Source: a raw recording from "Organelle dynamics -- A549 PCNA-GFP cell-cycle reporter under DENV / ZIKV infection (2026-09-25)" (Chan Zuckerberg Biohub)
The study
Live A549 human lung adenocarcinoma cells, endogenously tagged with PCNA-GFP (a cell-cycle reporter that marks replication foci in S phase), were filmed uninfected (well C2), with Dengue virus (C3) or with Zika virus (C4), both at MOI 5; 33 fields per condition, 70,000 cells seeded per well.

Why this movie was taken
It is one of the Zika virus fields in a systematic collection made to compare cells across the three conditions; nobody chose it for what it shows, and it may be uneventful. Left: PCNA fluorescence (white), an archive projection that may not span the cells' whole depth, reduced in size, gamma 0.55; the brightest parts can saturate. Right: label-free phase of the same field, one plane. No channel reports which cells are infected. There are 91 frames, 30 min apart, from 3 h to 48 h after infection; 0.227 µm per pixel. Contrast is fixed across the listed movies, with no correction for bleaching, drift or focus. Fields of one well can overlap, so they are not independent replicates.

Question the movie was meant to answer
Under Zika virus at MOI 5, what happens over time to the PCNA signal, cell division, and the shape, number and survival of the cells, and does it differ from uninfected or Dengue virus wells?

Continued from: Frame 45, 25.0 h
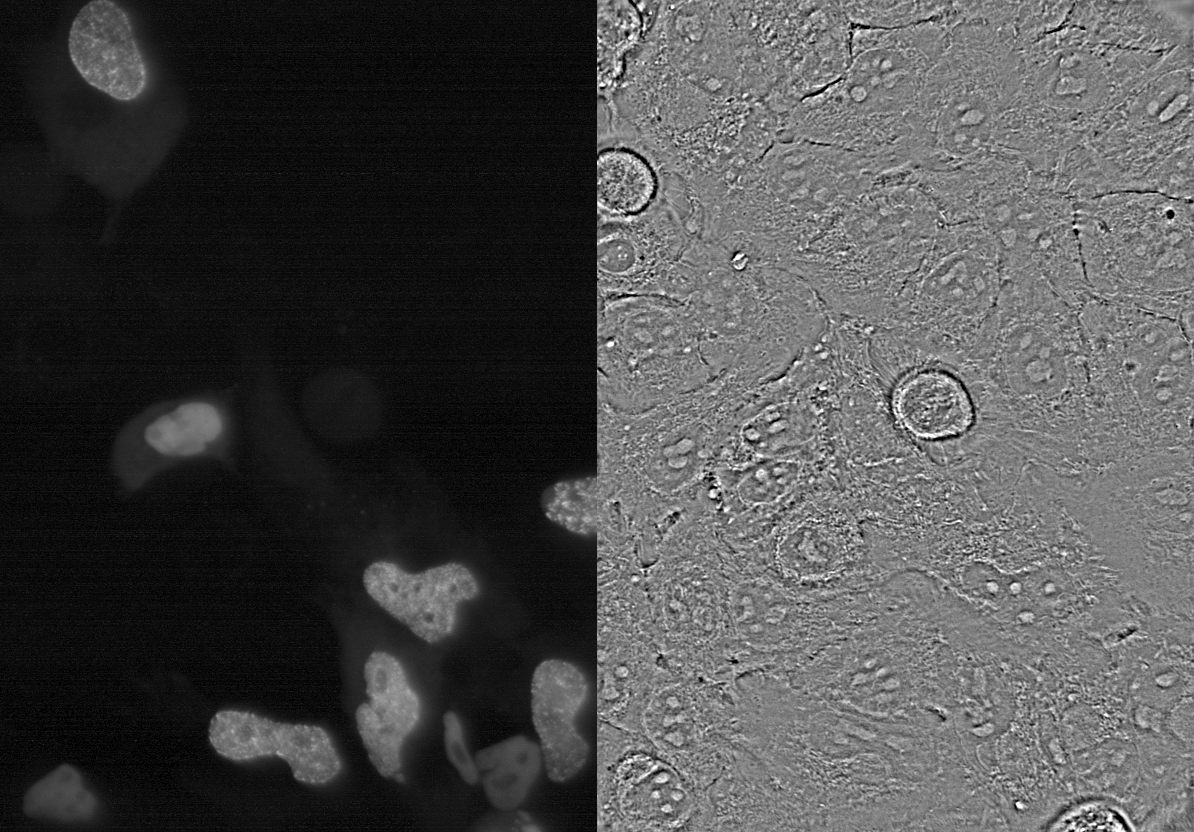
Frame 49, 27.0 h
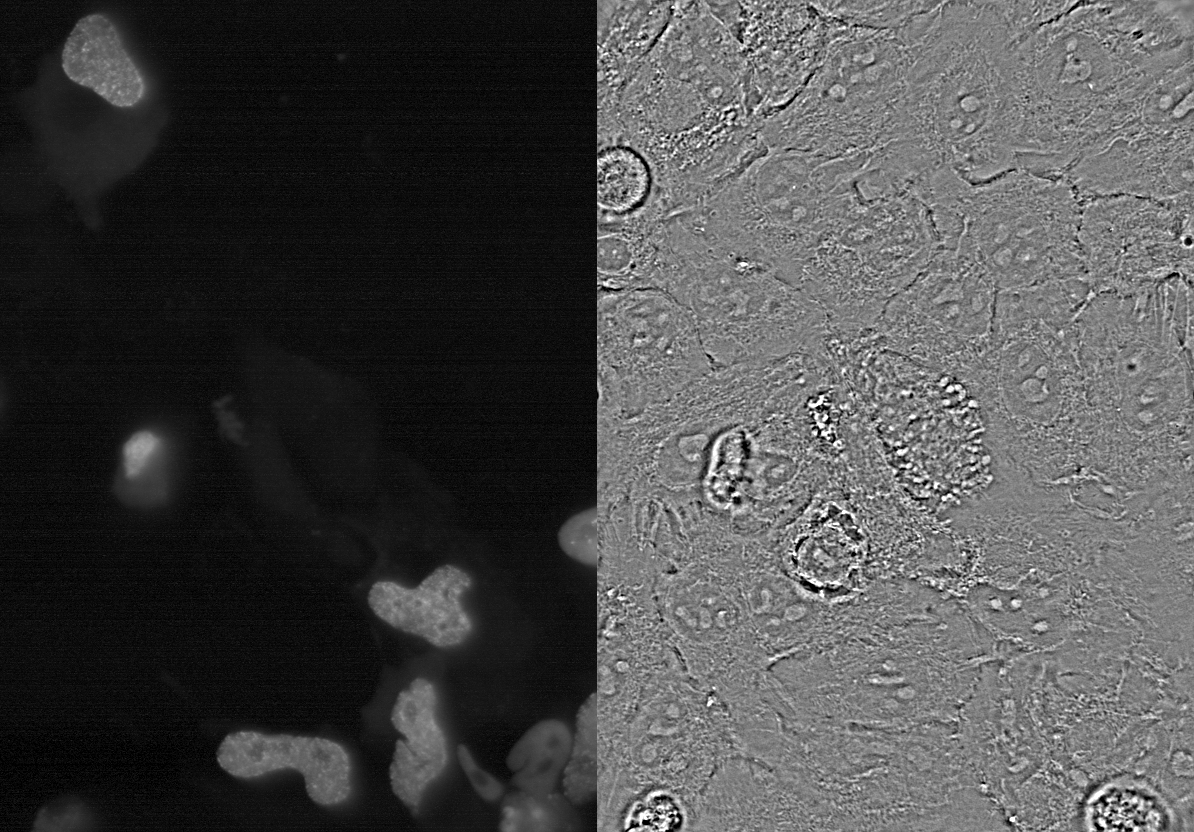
The first replicating cell has finished S phase, while both daughters of the lobed cell are probably dying. In the nucleus at the sheet's right border, PCNA thinned to a few coarse foci over a darker nucleoplasm by 26.5 h, then became almost smooth by 27.0 h, so clamps were probably unloaded on entry to G2. It had held foci for about 17 h, somewhat longer than the 12 to 15 h of uninfected cells in the control well. The other replicating nuclei remain granular, after 11 to 14 h.

The lobed cell's two daughters never gained foci and failed within an hour of each other, about 17 h after their birth. In the one that had crawled to the lower left, PCNA broke into lumps amid blebbing at 25.5 h, then the cell shrank. The one beside the former gap kept smooth PCNA until 26.0 h, then collapsed into a ragged, bright body by 26.5 h and became a small refractile mass. Both sequences fit apoptosis. Damage inherited from their mother, whose lobe may have entered mitosis under-replicated, could explain the paired timing; viral injury is also possible but unproven.

The central rounded cell became two granular lobes at 25.5 h and respread, probably after cytokinesis, though two separate daughters are not clear. The left-border cell has stayed round for 3 h, suggesting prolonged mitosis or early death.

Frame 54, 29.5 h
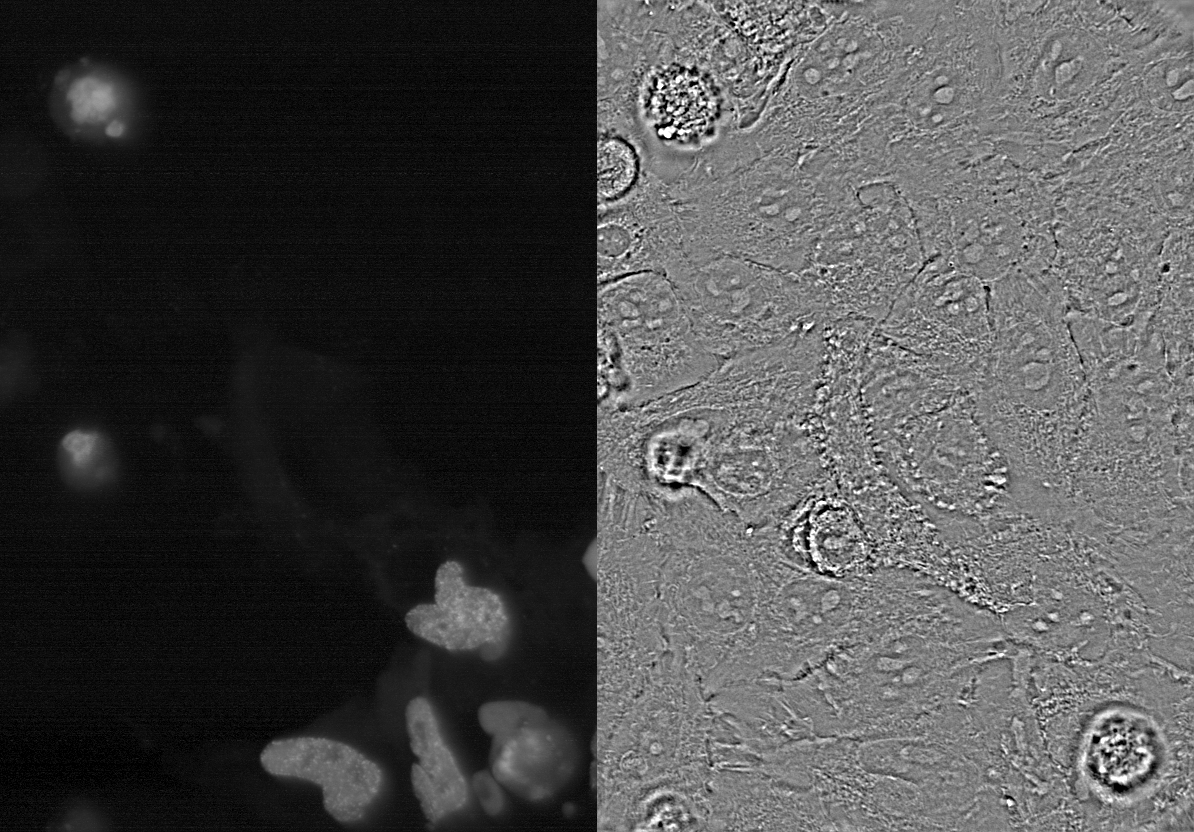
The tagged cell near the upper margin has probably died before completing S phase. Its nucleus still held fine PCNA foci, some along the rim, at 28.0 h. By 28.5 h the cell had abruptly retracted and blebbed, pulling in its PCNA-containing cytoplasm, and by 29.0 h its PCNA had broken into bright lumps. At 29.5 h it is a granular sphere with a compact mass and a separate small body. Mitosis would normally spread PCNA through the cell, so this fits apoptotic chromatin condensation and fragmentation better. It had held foci for about 14 h, no longer than uninfected cells do, so a replication stall before death is not shown; infection is a possible trigger but is not measured.

The lobed cell's dead daughter remains a small, PCNA-bright remnant. Three other nuclei still hold foci after 13 to 16 h, close to the uninfected span; the notched one has also grown a dimmer bulge, possibly a nuclear bleb. The nucleus that cleared its foci largely left view, so its G2 cannot be followed.

The central granular cell kept flattening, while the left-border cell has been round for 5.5 h, too long for normal mitosis.

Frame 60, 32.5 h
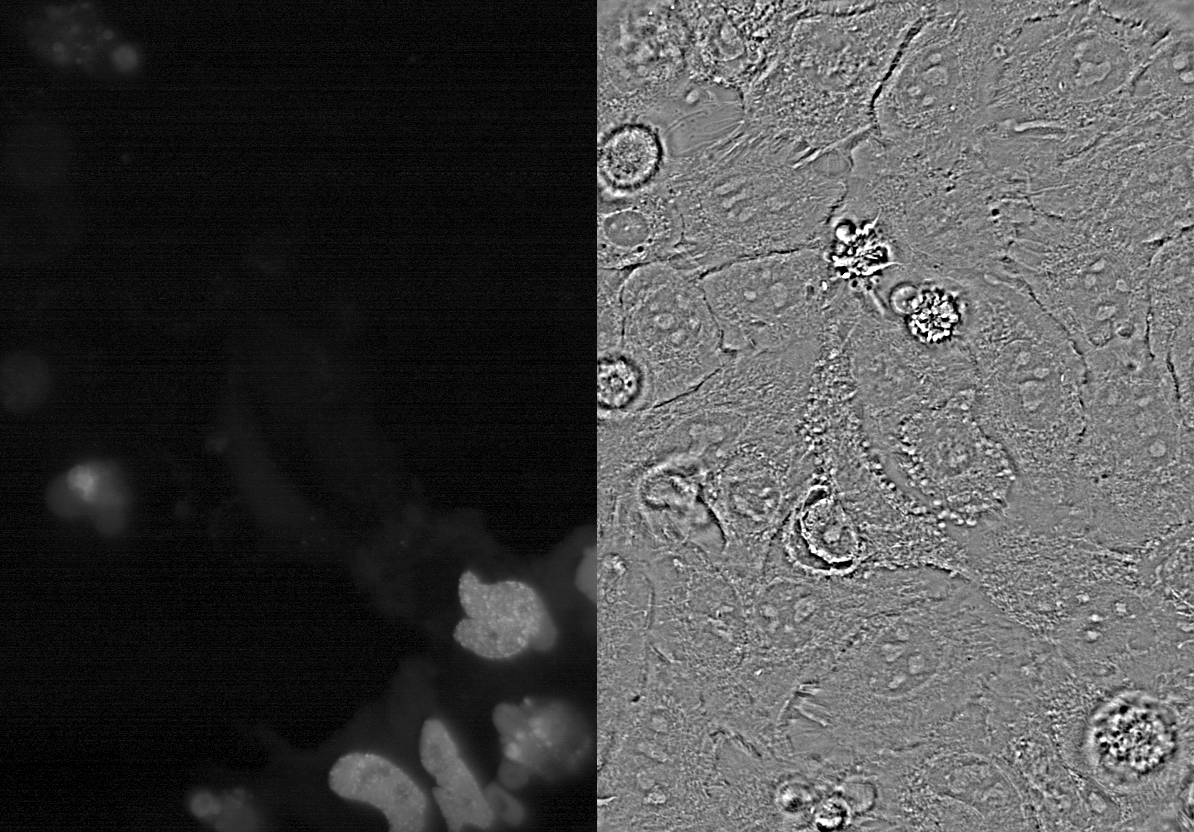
Cell death continues, now in a neighbouring pair without detectable PCNA. In the sheet's upper middle, one cell broke into blebs by 30.5 h, and its neighbour did so by 31.5 h; both shrank to compact, refractile bodies by 32.5 h. This fits apoptosis. Shared infection or a signal from the first dying cell could explain the pairing, but neither is measured. The cell that died near the upper margin probably then ruptured: between 30.0 and 30.5 h its sphere vanished and most PCNA was lost, leaving dim lumps, as expected if the membrane opened late in death. The lobed cell's dead daughter has swollen and lost phase contrast, perhaps also from membrane failure.

The notched nucleus still holds foci. The curved and elongated nuclei look smoother, but slight defocus could do this, so S exit is unproven. The first replicating nucleus came partly back into view at the right border, still smooth and unrounded at 32.5 h, about 5.5 h after clearing its foci. That is already twice the 2 to 2.5 h that the two earlier cells needed to reach mitosis. The left-border cell remains round after 8.5 h. No clear division occurred.

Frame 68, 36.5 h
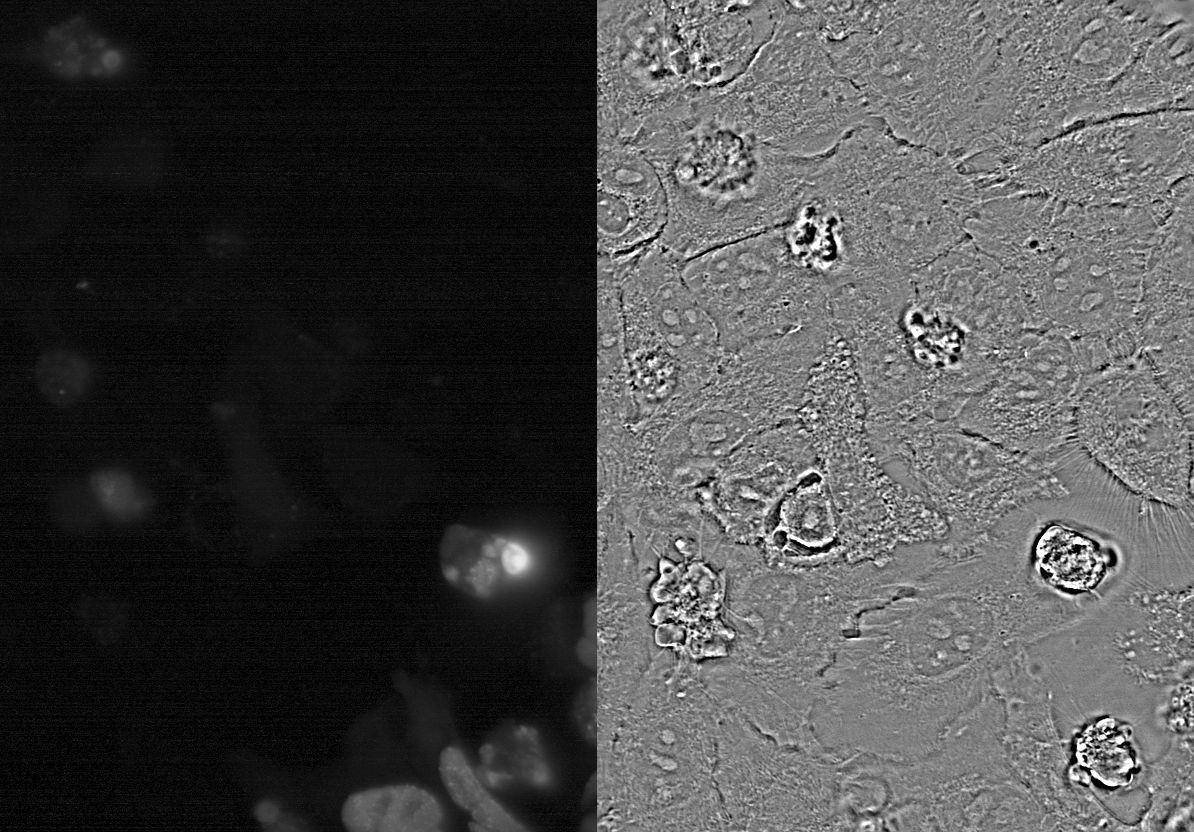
Two more tagged cells have died, one of them in the middle of replicating its DNA. The notched nucleus still held PCNA foci at 33.0 h, 17 h after gaining them; by 34.0 h its cell had retracted and blebbed, and PCNA had collapsed into granular lumps and a bright mass. By 35.0 h the cell was a refractile sphere, as in apoptotic chromatin condensation and fragmentation. Near the lower-right corner, the dim, smooth nucleus and its detached fragment were intact at 35.5 h; at 36.0 h a cell there blebs and retracts, baring substrate, and lumps of PCNA replace both, so the cell that shed the fragment probably died, outside S phase.

The first replicating cell is still undivided at the right border about 9 h after clearing its foci. Its smooth nucleus became deeply lobed from 33.0 h, and by 36.5 h the cell retracts on fibres, reopening the sheet.

A cell beside the left border, with barely detectable PCNA, pulled in on spiky processes by 36.0 h and was heavily blebbed by 36.5 h, probably dying too. Both long-rounded left-border cells lost their refractile rims by 36.0 h without respreading, which favours death over mitosis. Yet division has not stopped: in the upper right of the sheet, a cell without detectable PCNA split into two lobes at 33.5 h and left two flat daughters by 34.5 h. The curved and elongated nuclei remain faintly granular, so S exit is unproven.

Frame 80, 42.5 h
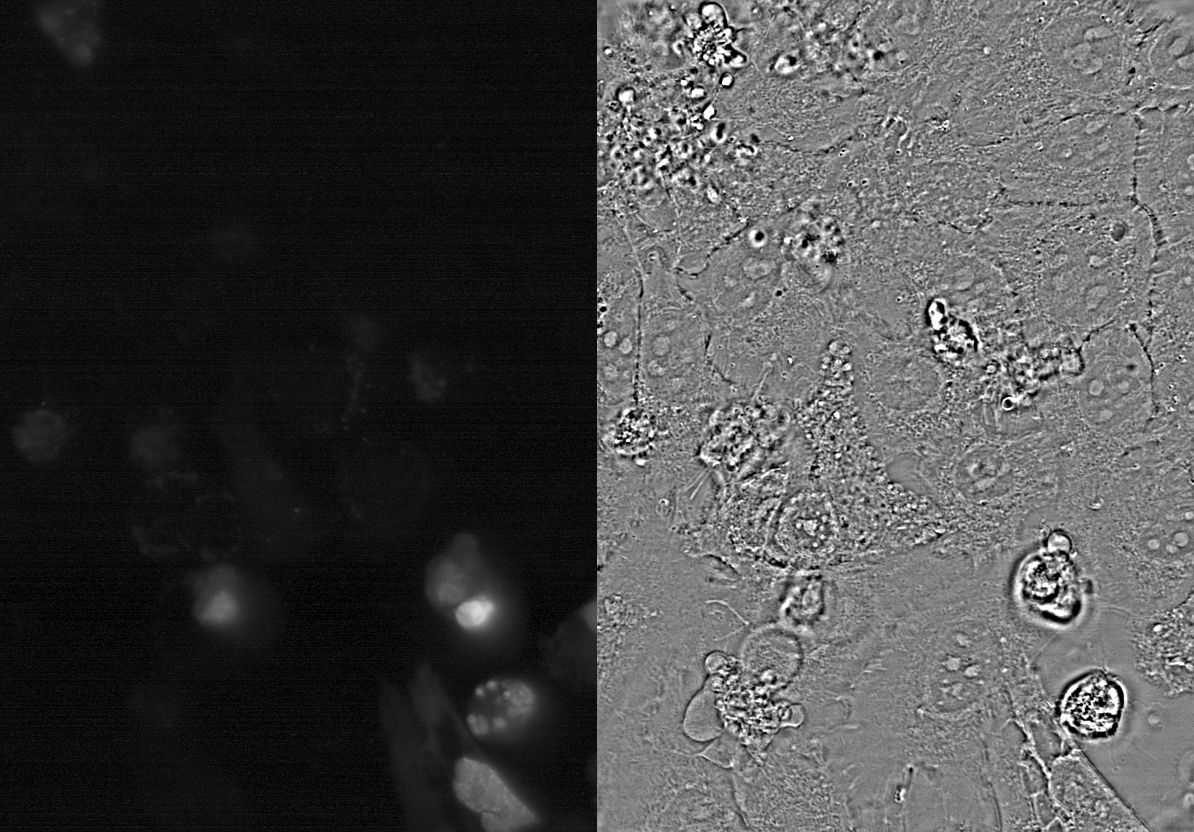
Cell death keeps accumulating, and already dead cells are breaking down. In the tagged cell that died near the lower-right corner, PCNA gathered into beads around the periphery by 37.0 h and stayed that way for more than 5 h inside a refractile sphere. That fits fragmented apoptotic chromatin better than replication foci or mitosis. The notched cell's corpse keeps one bright PCNA mass, while its dimmer lumps faded or merged.

The blebbed cell beside the left border swelled into large, clear balloons by 38.5 h, probably taking up water as its membrane failed. Two further cells with little PCNA newly blebbed, one by 39.5 h and one by 41.5 h. At the upper left, a rounded body came apart into scattered vesicles by 42.5 h.

Many flat cells survive. The first replicating cell respread at the right border, so its retraction was reversible, but it still shows smooth PCNA and no division. The elongated nucleus remains faintly granular about 27 h after it gained foci, far beyond the uninfected span, while its curved neighbour has left view. Stalled forks, clamps left on DNA or uneven packing of chromatin in a deformed nucleus could each give this weak texture. A cell near the upper left rounded at 39.0 h and flattened by 39.5 h without clear daughters. Which cells are infected remains unknown.

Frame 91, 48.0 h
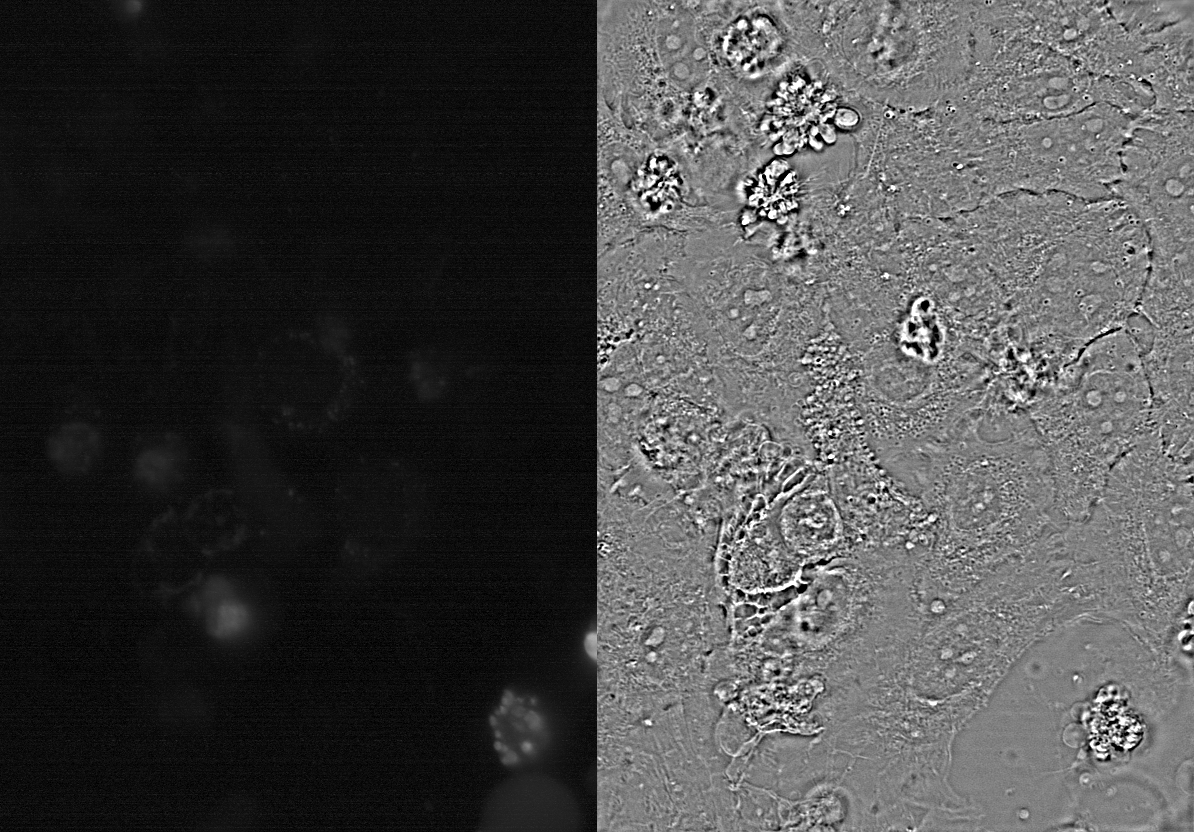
The field ends with division and death running side by side. Near the upper right, a cell without detectable PCNA drew in at 45.0 h, was two rounded lobes on retraction fibres at 45.5 h, and had flattened into two cells by 46.0 h. Beside the left border another rounded at 47.0 h with a band across its middle, probably the metaphase plate, and is two abutting daughters at 47.5 h. Mitosis and cytokinesis therefore still work in some cells 48 h after exposure; whether these are infected is unknown.

Dead cells keep detaching. The notched cell's corpse tumbled, its bright PCNA mass swinging from one side to the other by 44.5 h, then drifted almost out of view, so it had lost its anchorage. The beaded corpse lost its smooth, refractile outline from about 46.0 h and became a cluster of blebs, still holding dimming PCNA lumps. The tagged cell with the elongated nucleus retracted to thin fibres and had left view by 44.5 h, opening bare substrate; its fate is unknown. The ballooned cell's clear blebs largely collapsed, probably by rupture. Three blebbed clusters appeared at the upper left between 47.0 and 48.0 h; these may be new deaths or drifting corpses.

Many flat cells survive, but no intact nucleus with clear replication foci remains in view, partly because tagged cells died or left.

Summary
A549 cells load PCNA onto DNA as they replicate, unload it when S phase ends, and disperse it at mitosis. Two S-phase nuclei cleared their foci by about 6.0 to 7.5 h, and their cells divided at 9.0 to 10.0 h, with no visible G2 or mitotic delay. Seven nuclei then gained foci between 10.0 and 16.0 h, including both sisters of two probable pairs. Only the first of them was seen to finish S phase, after about 17 h (10.0 to 27.0 h); it stayed smooth and undivided at the right border for at least 15 h more. Two others died with foci (28.5 and 34.0 h), two left view, and two deformed nuclei stayed faintly granular for more than 20 h. Meanwhile the cells closed most of the gap in the sheet. Tagged deaths began at 20.0 h, with blebbing, clumped PCNA and refractile bodies, and included cells with smooth PCNA, among them both daughters of the lobed cell (25.5 and 26.5 h). Cells without detectable PCNA died too, from about 23 h, yet others still divided at 33.5, 45.5 and 47.0 h. By 48.0 h corpses, bare substrate and many surviving flat cells coexisted.

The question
This movie answers partly. PCNA cycling and division looked normal early (3.5 to 11.0 h). Deaths accumulated from 20.0 h, division became sparse after about 25 h but never stopped, and intact PCNA-bright nuclei almost disappeared, through death and departure from view. In three uninfected fields, seven nuclei held foci for about 12 to 15 h and one for at least 16 h, and cells replicated and divided to 48 h with almost no corpses. An S phase of 13 to 17 h is therefore not clearly abnormal here; a second Zika field also had one of about 13 h. Death is the clearest difference: refractile, blebbed corpses built up in both Zika fields and in one Dengue field (from about 21 h), so this comparison does not separate the two viruses. Few fields were compared, fields of one well may overlap, infection is unmarked, and neither deaths nor net cell number were counted systematically.

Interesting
1. Some cells reached late S or G2 and went no further: one stayed undivided at least 15 h after clearing its foci, against 2 to 3 h in the early cells and in one uninfected cell, and one nucleus was faintly granular about 27 h after S entry. A late-S or G2 checkpoint, viral or not, could explain this. I am fairly sure of the delay in the first and unsure that the second was still replicating. In other cells, neural progenitors, Zika causes DNA damage and unscheduled mitotic entry (PMC9093132), a different outcome. Pulse EdU at 36 h and stain γH2AX, cyclin B1 and viral envelope protein in all wells.

2. Nuclei changed from mostly oval to folded, budded or elongated, and one finger probably pinched off by 23.0 h; that cell probably died at 36.0 h. Most nuclei in the uninfected fields stayed oval or mildly lobed, while irregular ones also appeared in the Dengue field. Zika and Dengue shrink vimentin into a cage-like structure in other cells (PMC12968617), which might press on nuclei, but crowding could as well. The deformation is clear; a viral link is a guess. Co-image lamin, vimentin and viral NS3, and score nuclear shape blind.

3. Sisters can share a fate or not. Two pairs entered S about 2 h apart, after G1 phases of roughly 4 to 10 h, whereas the lobed cell's daughters never entered S and died within an hour of each other, 17 h after birth. Inherited damage from an under-replicated micronucleus could explain the paired death; a shared infection could too. One such pair is weak evidence. Track daughters of micronucleated mothers in all wells with a p21 or 53BP1 reporter.

